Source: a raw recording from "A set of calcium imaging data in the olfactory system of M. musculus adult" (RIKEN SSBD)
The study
In vivo two-photon GCaMP imaging of the adult mouse olfactory system (sensory neuron cell bodies, their axon terminals in glomeruli, mitral/tufted cells), comparing activity during nasal airflow (natural breathing, artificial sniffing or continuous flow) and during odors at several dilutions.

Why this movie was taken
It is one full-field recording of many in the odor series, not chosen for what it shows. A tracheotomized mouse expresses GCaMP3 (brighter when calcium rises) in mitral/tufted cells; that these are dendrites in glomeruli is inferred. Odor: cineol 1:100 (dilution inferred from the file name). Artificial sniffing, one cycle per 0.6 s (inferred). Both panels show the same 509 x 509 µm field, 1.99 µm per pixel. Left: fluorescence in gray, fixed contrast. Right: dF/F against the mean of 48-53 s; black no change, red +30%, yellow +80%, white +150% or more, blue -25%, cyan -50%. 88 frames, 0.429 s apart, 3-frame running mean, 39.9 to 77.3 s of an 81 s recording. Odor times are not recorded; onset near 55 s is inferred from other trials, offset unknown. No motion or bleaching correction; detector offset not subtracted. Single sniffs cannot be resolved; fast flicker or banding may be aliasing.

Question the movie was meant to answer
Does mitral/tufted cell fluorescence change around the odor presentation, and if so where, when and in which direction?

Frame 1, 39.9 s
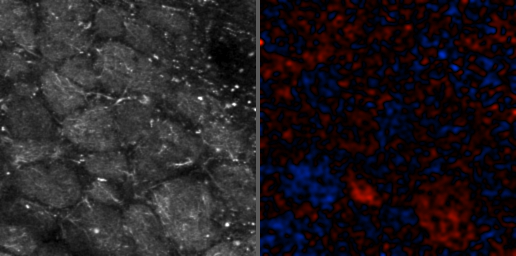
The mitral and tufted cells of the olfactory bulb are at work here before any odor is expected, each glomerulus holding its own level of ongoing activity. Their GCaMP3-filled dendritic tufts probably make up the rounded, finely textured domains, many around 100 µm across, separated by darker borders where periglomerular cells and vessels would lie unlabelled. The brighter strands between domains are probably dendrites.

From other work, sensory neurons expressing the same receptor converge on a glomerulus and release glutamate onto these tufts, while local interneurons and inhibition between glomeruli shape the output. Sensory neurons also respond to airflow itself, so artificial sniffing can drive the bulb without odor. Cineol should recruit glomeruli whose receptors bind it, and may suppress others; the experiment asks which, when and in which direction.

At present, most glomeruli sit near their 48-53 s reference level, with only speckled noise. A large glomerulus and a small one nearby are modestly above it, while another large one is modestly below. Because these deviations fill whole glomeruli, they probably reflect shared fluctuations in input or network state, perhaps sniff-driven, although aliasing of the sniff rhythm could contribute. None can be called an odor response.

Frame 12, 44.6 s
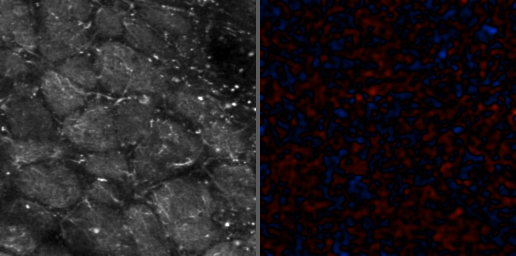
The mitral and tufted cells are still showing ongoing activity that rises and falls glomerulus by glomerulus, with no sustained response. The small glomerulus that was above reference falls back within about a second. Its large neighbour stays below reference a little longer, recovers by about 41.6 s, then goes weakly above and weakly below again. A domain beside it switches from below to above in under a second. By 44.6 s nearly all glomeruli are close to reference, with only speckled noise left.

These reversals support the earlier reading of transient fluctuations. Because neighbouring glomeruli change at different times and in opposite directions, whole-field brightness drift or tissue movement is an unlikely cause. Each tuft population probably follows its own receptor-specific input and local inhibition, perhaps with bursts shared by sister cells, though residual sniff aliasing could add to it. The swings set the background that any cineol response must exceed in size or duration.

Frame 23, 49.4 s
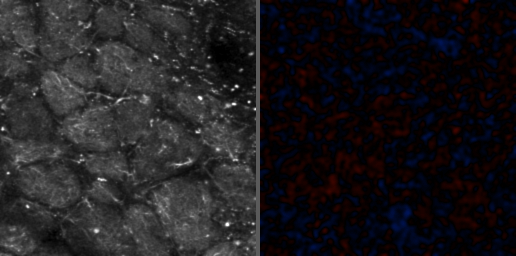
The mitral/tufted cells show another round of brief, glomerulus-scale fluctuations, still before the inferred odor onset. Around 45.5 s the tufts in a large oval glomerulus rise modestly, while a large one farther up falls below reference. By 46.8 s the oval one has faded, the tissue below it and a glomerulus along the lower edge are up, and a small glomerulus between them is down. Most of this is gone by 48.5 s, and by 49.4 s the lower-edge glomerulus has swung below reference.

That reversal fits sniff-driven or spontaneous input shaped by local inhibition, as before. However, the rises sit progressively lower in the scan, as aliasing between line scanning and the sniff cycle could produce, so this order should not be read as activity spreading. The final quiet is also partly built in, because these frames enter their own 48-53 s reference. No glomerulus holds a change.

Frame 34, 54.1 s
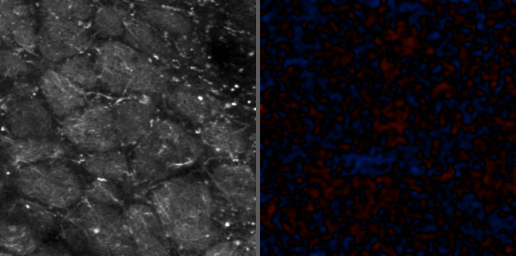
The mitral/tufted cells remain in their resting, sniff-driven state, and no glomerulus shows a sustained change up to just before the inferred odor onset. Many tufts sit slightly below reference around 50-51 s, and weak rises are scattered across the field by 52.4 s. Dips and rises must roughly balance here, because most of these frames define the reference.

At 53.2 s a lower-edge glomerulus is modestly up while a central one and part of its larger neighbour are down. A second later the rise has largely faded, but the dip remains. Lateral inhibition between glomeruli could produce such opposite signs. However, the dip forms a flat band along the scan lines that crosses a glomerular border, so sampling those lines at a different sniff phase is at least as likely.

The dip is no larger than earlier fluctuations, so it is not evidence of odor suppression. A cineol response should instead respect glomerular borders and outlast these swings.

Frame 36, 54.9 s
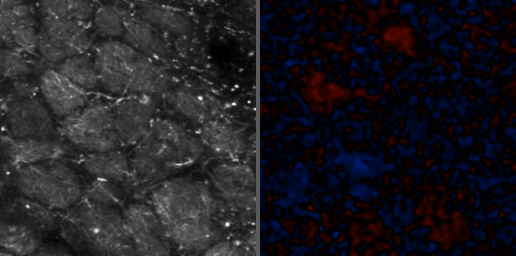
Small groups of mitral/tufted cells again drift from their reference levels close to the inferred odor onset, but no clear odor response has begun. The tufts of a small glomerulus near the upper edge strengthen into a compact patch by 54.5 s and hold it at 54.9 s, and the oval glomerulus on the left follows with a patchy rise; a large lower glomerulus is barely up. Averaged over each glomerulus these rises reach only about +8% and +5%, inside the range of the earlier swings. Two repeat trials of this field show no such rise in the upper-edge glomerulus at this time, so sniff-driven or spontaneous input is a likelier source than cineol.

The central dip has persisted and become less band-like, now largely filling one small glomerulus at about -7% and extending into the one below. That weakens the scan-line explanation. Local inhibition or reduced input could lower calcium there, but the dip began before the inferred onset and is no deeper than earlier ones, so it cannot yet be called odor suppression.

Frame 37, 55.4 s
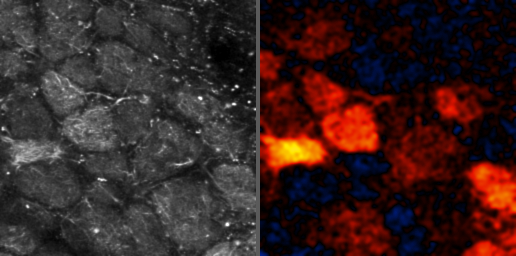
The mitral and tufted cells of a selected set of glomeruli now respond strongly, at the time expected for cineol. Within one frame, the tufts of a flat glomerulus at the left edge jump to about +65% on average and +80% in places. Its round neighbour and one at the right edge reach about +35%, the lower-right corner one nearly +30%, and a few others rise less. Each frame averages three, so the underlying jump is probably steeper than this. The stronger rises stop at glomerular borders and exceed every earlier fluctuation, and in two repeat trials the same glomeruli rise within half a second of this time, so receptor-specific odor drive is the likeliest cause. Sensory neurons probably release glutamate onto these tufts, depolarizing them and admitting calcium. Unequal rises may reflect receptor affinity and local inhibition.

The oval glomerulus strengthens together with a strand leaving it, which could be a dendrite of the same cells, although the round glomerulus rises with them too. The small upper-edge glomerulus has faded, so its earlier rise was probably a background fluctuation.

Several interspersed glomeruli are weakly below reference. Lateral inhibition could contribute, but these dips remain within the earlier range.

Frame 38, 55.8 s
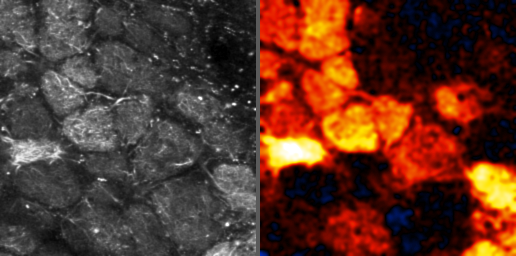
The mitral and tufted cells of a second group of glomeruli have now joined the response. The large upper glomerulus, the small one below it and the one beside the round glomerulus go from near reference or weakly raised to roughly +50-60%. Those already active read higher too, the flat left-edge glomerulus near the top of the scale, the right-edge one close to +90% and the round one +65%. However, each frame averages three, and one abrupt step in the round and left-edge glomeruli would give just this climb. Their calcium probably jumped in a single frame time, as a strong synchronous sensory volley would produce, and need not be accumulating sniff by sniff.

For the upper glomeruli, being scanned earlier in each frame could mimic a delay. That cannot explain the round glomerulus's neighbour, scanned on nearly the same lines, so its later rise probably reflects slower or weaker receptor drive, or early local inhibition.

The upper-central glomerulus loses its dip and is only about +6% beside strongly active ones, so recruitment remains selective. Only small dips persist lower down, giving no clear odor suppression yet.

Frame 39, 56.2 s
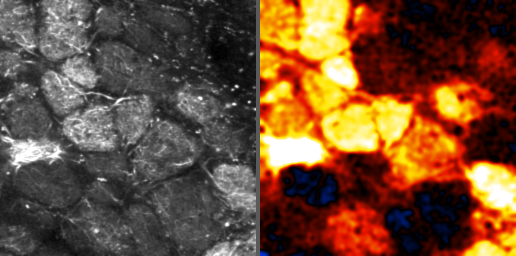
The mitral and tufted cells that joined later now catch up with the early ones. The round glomerulus and its neighbour both stand slightly above +100%, so the neighbour's lag was probably slower recruitment rather than a lasting weaker response. The small glomerulus below the large upper one averages about +135%, overtaking the round one, and the large upper one exceeds +100%. For the round glomerulus, the rise across these three frames is what one sudden step would show after three-frame averaging, so it gives no clear evidence of calcium building across sniffs; in the later group the jump probably came about one frame later.

Activity is uneven within some glomeruli: the large central-right one is patchy, and the one above it is strongest on one side. Sister tufts may differ in firing or local inhibition, or unlabelled processes may dilute the signal.

The upper-central glomerulus now rises weakly, to about +10%, far below its neighbours; weak drive or out-of-focus light from them could produce this. Below the left-edge glomerulus, and in the large lower-right one, shallow dips persist in patches, but averaged over each glomerulus both remain at reference, so inhibition is not yet shown.

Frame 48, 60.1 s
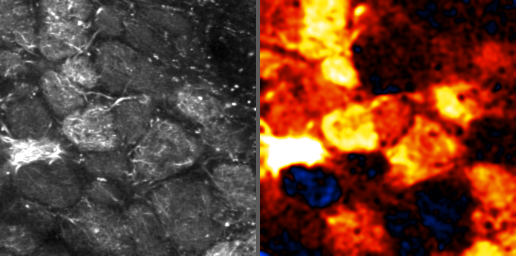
The recruited mitral and tufted cells reach their strongest response around 56.5-57.1 s, then split into sustained and transient groups. The round glomerulus's neighbour, recruited late, briefly overtakes it near +150%, then falls to about +35% by 60.1 s, while the round one stays near +85%. The right-edge glomerulus also drops steeply, from about +125% to +50%. The lower-central one instead peaks later, near +47% at 58.4 s, before easing to +33%. The flat left-edge one saturates the scale, but its fluorescence already eases slightly after 57.1 s. These differing courses argue against bleaching or a uniform loss of drive. Other work finds comparably varied, often adapting glutamate input to these cells [PMC8059884], so sensory drive may set much of this, with local inhibition adding to it.

The upper-central glomerulus joins weakly and briefly, peaking near +16% at 56.7 s and fading by about 58.5 s, either through weak drive or through stray light from its neighbours.

Below the left-edge glomerulus, a dip of about 3-4% settles across the domain only after 59 s. It respects the border, but it is no deeper than this domain's own earlier swings and has lasted about a second, so suppression by lateral inhibition or reduced input is possible, not established.

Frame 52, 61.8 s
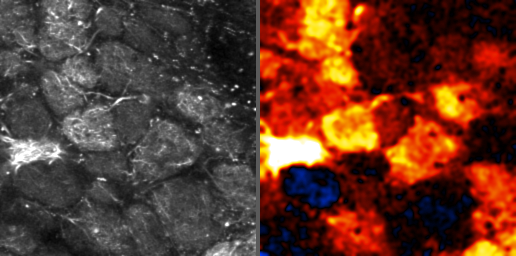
The mitral and tufted cells have entered a slow, uneven decline, with most recruited glomeruli still active. The round glomerulus's neighbour keeps falling, from about +34% to +18%, while the round one eases from about +85% to +70%, centre and rim losing similar amounts and the rim staying higher. The small glomerulus below the large upper one drops from above +100% to about +75%, yet the lower-right corner one holds near +70%. These unequal falls suggest drive waning separately in each glomerulus, probably from receptor adaptation and local inhibition; a shared odor offset would more likely make all of them fall together, although slow odor clearance could blur this.

The strand at the round glomerulus's upper border stays near +50% while the neighbour beside it fades. It may therefore carry a dendrite of the round glomerulus's cells, which makes its earlier assignment to the oval one less secure.

Below the left-edge glomerulus, the dip now holds across the domain at about 5%. It has lasted more than two seconds, longer than the swings seen earlier in this domain, though no deeper, which makes sustained inhibition or reduced input more likely. The large lower-right glomerulus is at reference on average, so it shows no suppression.

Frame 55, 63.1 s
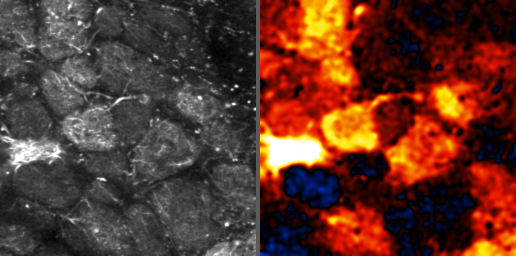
The mitral and tufted cells continue their slow, uneven decline, with no new glomerulus recruited. The small glomerulus below the large upper one falls from about +75% to +60%, and the right-edge and large central-right ones also ease, while the round glomerulus and the stronger side of the one above the central-right one hardly change. This mix still fits waning drive set separately in each glomerulus, by adaptation or local inhibition, better than a shared, abrupt loss of odor. The strand stays raised as the round glomerulus's neighbour fades beneath it, so it probably does not belong to that neighbour.

The dip below the left-edge glomerulus stays shallow, about 5-7%, but confined to its domain and now four seconds long; duration rather than depth marks it off from the earlier swings. Patchy specks below reference also appear in the weakly responding tissue to the right of the central-right glomerulus and in the large lower-right one. Averaged over each, however, the first is still slightly above reference and the second within about 1% of it, so neither broadening inhibition nor bleaching is shown.

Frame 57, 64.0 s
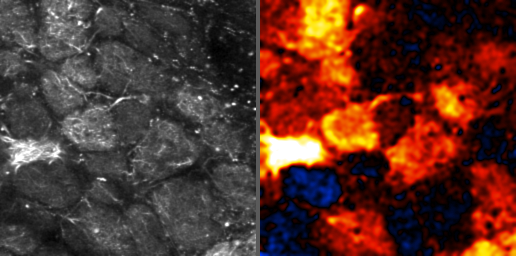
The mitral and tufted cells are still losing calcium slowly, and the decline now reaches glomeruli that were holding steady. The round glomerulus eases from about +70% to +56%, centre and rim alike, with the rim still higher. The stronger side of the one above the central-right glomerulus also weakens, as does the small one below the large upper one. The weakly active domain above the left-edge glomerulus slips from about +30% toward +20%, and the round glomerulus's late-recruited neighbour is within about 10% of reference.

The fall is still not shared by all: the large upper glomerulus and the lower-right corner one keep their level. Dwindling odor delivery is possible, but separate adaptation and inhibition explain this mixture better, and some input probably continues, because an abrupt end should cause a faster drop even with slow GCaMP3 decay.

The domain below the left-edge glomerulus stays below reference, perhaps slightly more deeply at about 7%, with no rebound as its active neighbours weaken. Dips in the lower-left tissue thin and then thicken again, so they remain within the flicker.

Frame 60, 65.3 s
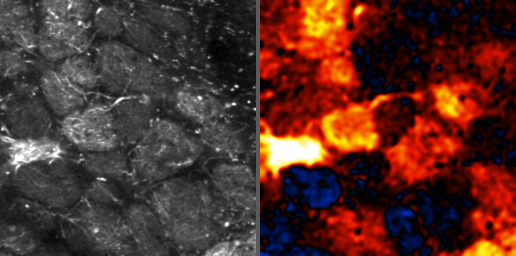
The mitral and tufted cells of several recruited glomeruli keep losing calcium slowly, while others hold. The large upper glomerulus drops from about +65% to +52% and the lower-central one from +26% to +20%; the small one beneath the large upper one and the central-right one ease slightly. The round glomerulus and the lower-right corner one change little. The left-edge one remains above the scale in most places, although its fluorescence is also declining slowly. This unequal persistence fits waning but continuing drive, and gives no sign of an abrupt odor offset.

Just right of the lower-central glomerulus, a dip of about 5% consolidates by 64.4 s in a narrow domain and holds to 65.3 s. This may be a second suppressed glomerulus, through local inhibition or reduced input: the same domain lies below reference at this time in two repeat trials, so chance noise is unlikely. Some dips earlier assigned to the large lower-right glomerulus probably belong here.

Suppression below the left-edge glomerulus persists without rebound. The upper-central glomerulus, with scattered specks below reference, averages no lower than reference, so it is not suppressed.

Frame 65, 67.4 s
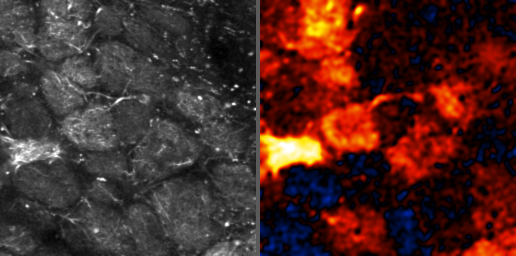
The mitral and tufted cells now lose activity faster in several recruited glomeruli, while the main suppression relaxes only slightly. Most of the fall comes after 66.6 s: the glomerulus above the central-right one drops from about +47% to +32% on average, the corner glomerulus from about +65% to +35%, and the right-edge one halves to +10%. The round glomerulus and the lower-central one fall too, and the left-edge glomerulus comes back within the scale in places, so its calcium is falling as well. In two repeat trials many of the same glomeruli also start to fall between about 66.6 and 67.8 s, which a timed odor offset would produce and independent adaptation would not. Because each frame averages three, a single abrupt loss of drive would look like this gradual start.

Below the left-edge one, the suppressed domain becomes a little shallower, from about 6% to 4%, and the large lower-right glomerulus stays near reference. That small change could be noise or inhibition starting to wane.

The large upper glomerulus and the small one beneath it hold. Being scanned earlier in each frame could delay their apparent fall, or some input may persist. The narrow domain beside the lower-central one also remains suppressed.

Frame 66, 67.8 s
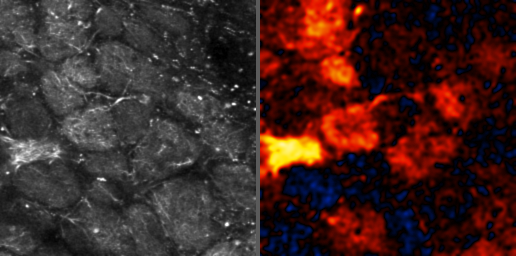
The mitral and tufted cells now lose calcium in nearly all recruited glomeruli at once, making this the most shared fall so far. In under half a second the left-edge glomerulus drops from about +120% to +90%, and the large upper one, which had been holding, falls from about +48% to +32%. The round glomerulus, its strand, the central-right one and the lower-right corner one also weaken, while the small one below the large upper one does not change.

Such a common drop fits odor offset or clearance better than separate adaptation in each glomerulus, and two repeat trials fall at the same time to within about half a second, as a timed offset would and a chance sniff dip would not. GCaMP3 decay and the three-frame averaging would soften even an abrupt loss of drive.

Suppression below the left-edge glomerulus and beside the lower-central one does not relax further. Inhibition or reduced firing may therefore outlast the excitation, which weakens the earlier suggestion that both wane together.

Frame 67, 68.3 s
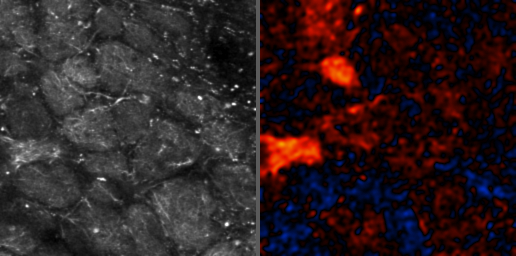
The mitral and tufted cells of most recruited glomeruli abruptly lose their remaining response, making a sudden end to odor drive the likeliest reading. The round glomerulus falls from about +29% to +9%, rim included, and the central-right one and the one above it come close to reference. The large upper glomerulus drops to about +13%, and the left-edge one from about +90% to +37%. Consecutive frames share raw images, so this steeper step is not independent of the one before; the better evidence against a single sniff dip is that the same fall occurs at this time in two repeat trials.

The small glomerulus below the large upper one eases only from about +43% to +37%, so its cells probably either keep firing a little longer, perhaps through a higher-affinity receptor, or clear calcium more slowly. It lags in both repeats as well, so this is a property of that glomerulus.

The right-edge glomerulus, strongly active earlier, goes straight through reference to a few percent below it. Its cells may be firing less than before the odor, through afterhyperpolarization, recruited inhibition or reduced input. Suppression beside the lower-central glomerulus remains, while the domain below the left-edge one is patchier.

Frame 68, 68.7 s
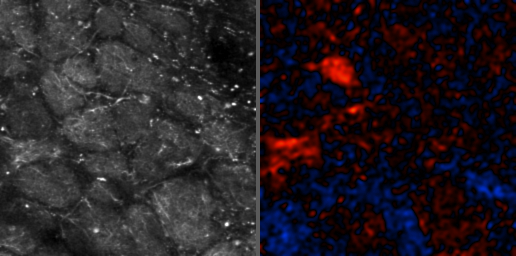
The mitral and tufted cells have now lost most of their cineol response, and the last strongly active glomeruli are decaying too. The left-edge glomerulus drops again, from about +37% to +14%, leaving its upper part strongest, and the large upper one returns almost to reference. The small glomerulus below it, which had barely changed, falls from about +37% to +24%. Its drive therefore probably ended slightly later or its calcium cleared more slowly; persistent firing now looks less likely. One odor offset, spread over successive frames by three-frame averaging and GCaMP3 decay, can account for the whole collapse.

A spot on the strand remains raised while the round glomerulus stays near reference, so that process may clear calcium slowly or belong to other cells.

The right-edge glomerulus deepens to about 7% below reference, and the domain beside the lower-central one and the lower-left tissue stand at about -7% and -8%. In contrast, the large lower-right glomerulus and the flat central one are at or just above reference, so bleaching, which would lower all of them, is not the main cause; lingering inhibition, afterhyperpolarization or reduced sensory input are better candidates.

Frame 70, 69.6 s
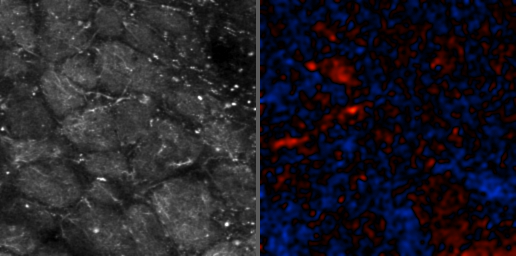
The mitral and tufted cells have nearly finished returning from the cineol response, and what remains is confined to small parts of the recruited territory. The small glomerulus below the large upper one halves again, from about +24% to +11%. Most of the left-edge glomerulus reaches reference, leaving a narrow strip along its upper side at about +11%. This progressive decay fits calcium clearance and GCaMP3 decay after odor offset.

The strip, the spot on the strand and another beside the small glomerulus fade less than the tufts around them. They may be thicker dendrites, which probably clear calcium slowly, or cells still firing; the tissue has also shifted by about half a micrometre since the reference period, which accounts for a small part of the excess beside such bright processes.

The lower-left tissue and the domain beside the lower-central glomerulus stay about 7% below reference, and the right-edge glomerulus reaches -9%. The domain below the left-edge glomerulus, by contrast, is back near reference, so its suppression ends soon after the excitation. The large lower-right glomerulus is weakly above reference; release from inhibition is possible, but the rise is within baseline fluctuations.

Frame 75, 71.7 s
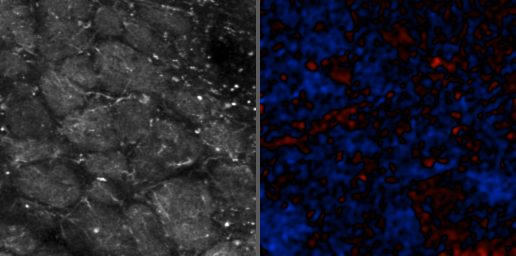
The mitral and tufted cells have almost finished recovering from cineol, and several formerly active glomeruli now sink below their pre-odor level. The right-edge glomerulus holds about 10% below reference, and the oval and large upper ones slide from near reference to about -7% and -6%. The large lower-right and flat central glomeruli stay at reference and the lower-right corner is slightly raised, so bleaching cannot explain this pattern. The same glomeruli end up low after the odor in two repeat trials, so a lasting post-odor reduction is likely; afterhyperpolarization, recruited inhibition or sensory neurons firing less after adaptation could each cause it.

The small glomerulus below the large upper one stays weakly raised until about 71.3 s, then shrinks toward reference, and the left-edge strip and strand spot also dim. Slow calcium clearance or a little remaining firing could produce this tail.

The large domain just below the left-edge glomerulus rises weakly around 70.4-70.9 s, then returns slightly below reference. Its cells may have rebounded briefly as inhibition lifted, but a baseline-like fluctuation explains it equally well. The lower-left tissue stays about 7-10% below reference, and the domain beside the lower-central glomerulus about 5-8%, with brief lightening.

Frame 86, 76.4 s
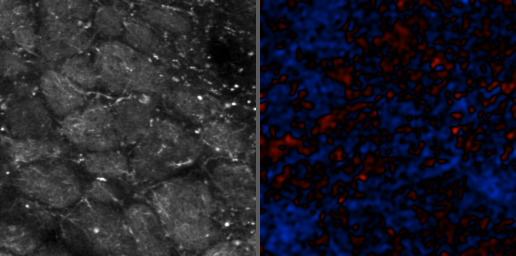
The mitral and tufted cells show patchy, brief fluctuations again, but on a baseline that has not fully returned to its pre-odor level. The right-edge glomerulus stays about 8-11% below reference, the large upper and oval ones about 6-8% below, and the domain beside the lower-central one mostly below, while the large lower-right glomerulus averages near reference. Lasting inhibition, afterhyperpolarization or reduced sensory input could hold these cells down; uniform bleaching would not spare the others.

The large lower-right glomerulus fades by 73.4 s, rises again to about +4% by 74.7 s, then returns near reference. The domain just below the left-edge glomerulus rises weakly at 74.7-75.6 s and largely fades by 76.4 s. Its recurrence makes spontaneous or sniff-driven input likelier than the post-inhibitory rebound I considered at 71.7 s, though aliasing could contribute.

The left-edge strip and the band along the round glomerulus's rim stop fading and level off at only a few percent. Their small ups and downs are within noise and need no renewed firing; the slight tissue shift beside bright dendrites may leave part of this residue.

The lower-left tissue reaches its lowest, about -13%, at 73.4 s and is shallower at 75.6 s before dipping again, so whatever holds it down varies.

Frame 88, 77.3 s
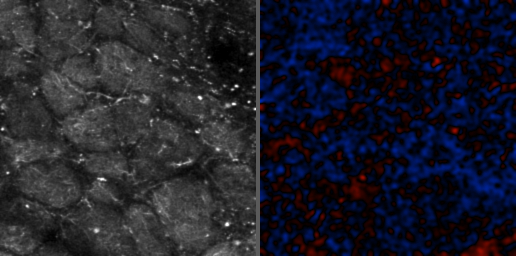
The mitral and tufted cells end this stretch with brief, weak fluctuations and no return of the cineol response, though some remain below their pre-odor level. A faint rise in the upper-central tissue is gone by 76.9 s, as one appears in a flat glomerulus in the lower centre. By 77.3 s that has largely faded, while the small glomerulus beneath it and the lower-right corner one are weakly raised. This downward order resembles the one near 46 s, so aliasing between scanning and the sniff cycle is as likely as real changes in input, and activity need not be spreading.

The right-edge glomerulus is still about 8% below reference and the large upper and oval ones about 5-7%, roughly nine seconds after the response collapsed. That is much longer than GCaMP3 decay and suggests a lasting reduction of firing or input in these glomeruli. The lower-left dip eases from about 9% to 2% within a second, so its hold is weaker, although one such swing does not rule out inhibition. The left-edge strip and rim band stay at or near reference.

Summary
Mitral and tufted cells receive glutamate from receptor-matched sensory neurons in each glomerulus, and local interneurons and lateral inhibition shape their output. GCaMP3 in their presumed dendritic tufts reports calcium. From 39.9 to about 54.9 s, glomeruli fluctuated weakly and briefly in both directions, mostly by less than 10%, probably from sniff-driven or spontaneous input, with possible aliasing.

At 55.4 s, selected glomeruli rose sharply, led by the left-edge, round and right-edge ones; in the round one the rise fits a single step blurred by the running mean. The large upper glomerulus and others joined by 55.8 s. Most peaked around 56.5-57.1 s. Some then declined within seconds, while others stayed active for more than ten, probably through different receptor drive, adaptation and inhibition.

Between about 67.4 and 68.7 s, most remaining responses fell together, as a single odor offset blurred by GCaMP3 decay and the running mean would. Brief fluctuations then resumed, but several glomeruli stayed about 5-11% below their pre-odor level to the end.

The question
Yes: fluorescence changed in a glomerulus-specific way, mainly upward. Rises appear at 55.4 s, expand by 55.8-56.2 s, persist unequally at 63.1 s and collapse by about 69 s. The left-edge glomerulus passed the +150% limit, its fluorescence suggesting about +200% or more; many others averaged roughly +40-150%, while the upper-central one rose only briefly, to about +16%.

Decreases are smaller, about 5-12%. The domain below the left-edge glomerulus stayed about 5% low from 59.2 to 68.3 s, marked by duration rather than depth, since it had dipped as far at 39.9 s. A narrow domain beside the lower-central glomerulus went low at 64.4 s and mostly stayed so; the lower-left tissue was low for much of the time after 63 s. The right-edge glomerulus, strongly excited before, sank to about -10% after 68 s. Unresponsive glomeruli that stayed near reference argue against bleaching.

Two repeat trials of this field show the same main rises, starting and ending within about half a second of these, and the same post-odor decreases. This supports a timed odor cause, but without recorded odor times or a blank-air trial, attribution to cineol itself rests on timing.

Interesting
1. Adjacent glomeruli followed different courses: the round one stayed raised, while its neighbour joined later, peaked near +150% and was within 10% of reference by 64.0 s, in the repeats too. Imaging of glutamate on these dendrites in other work finds that varied, often adapting sensory input accounts for much such diversity [PMC8059884]; presynaptic inhibition could also truncate the neighbour's drive. The difference is clear; its cause is not. Image sensory terminals and mitral/tufted tufts together, with and without GABA-B blockade.

2. Several glomeruli fell below their pre-odor level, some during the odor and some, notably the right-edge one, only after it. Lateral inhibition, afterhyperpolarization or reduced sensory input could do this; in other work, calcium suppression in these cells nearly always came with reduced glutamate input [PMC8059884]. The post-odor decrease is repeatable, its source uncertain. Image glutamate and calcium together, with blank-air trials and a longer record to see when it recovers.

3. The small glomerulus below the large upper one still averaged about +37% at 68.3 s while most others collapsed, then decayed by 69.6-71.7 s; it lagged in both repeats. A high-affinity receptor could keep responding to residual cineol, or its calcium could clear slowly. The delay is visible; the explanation is tentative. Record odor with a photoionization detector, test a dilution series, and image faster, locked to sniffing.

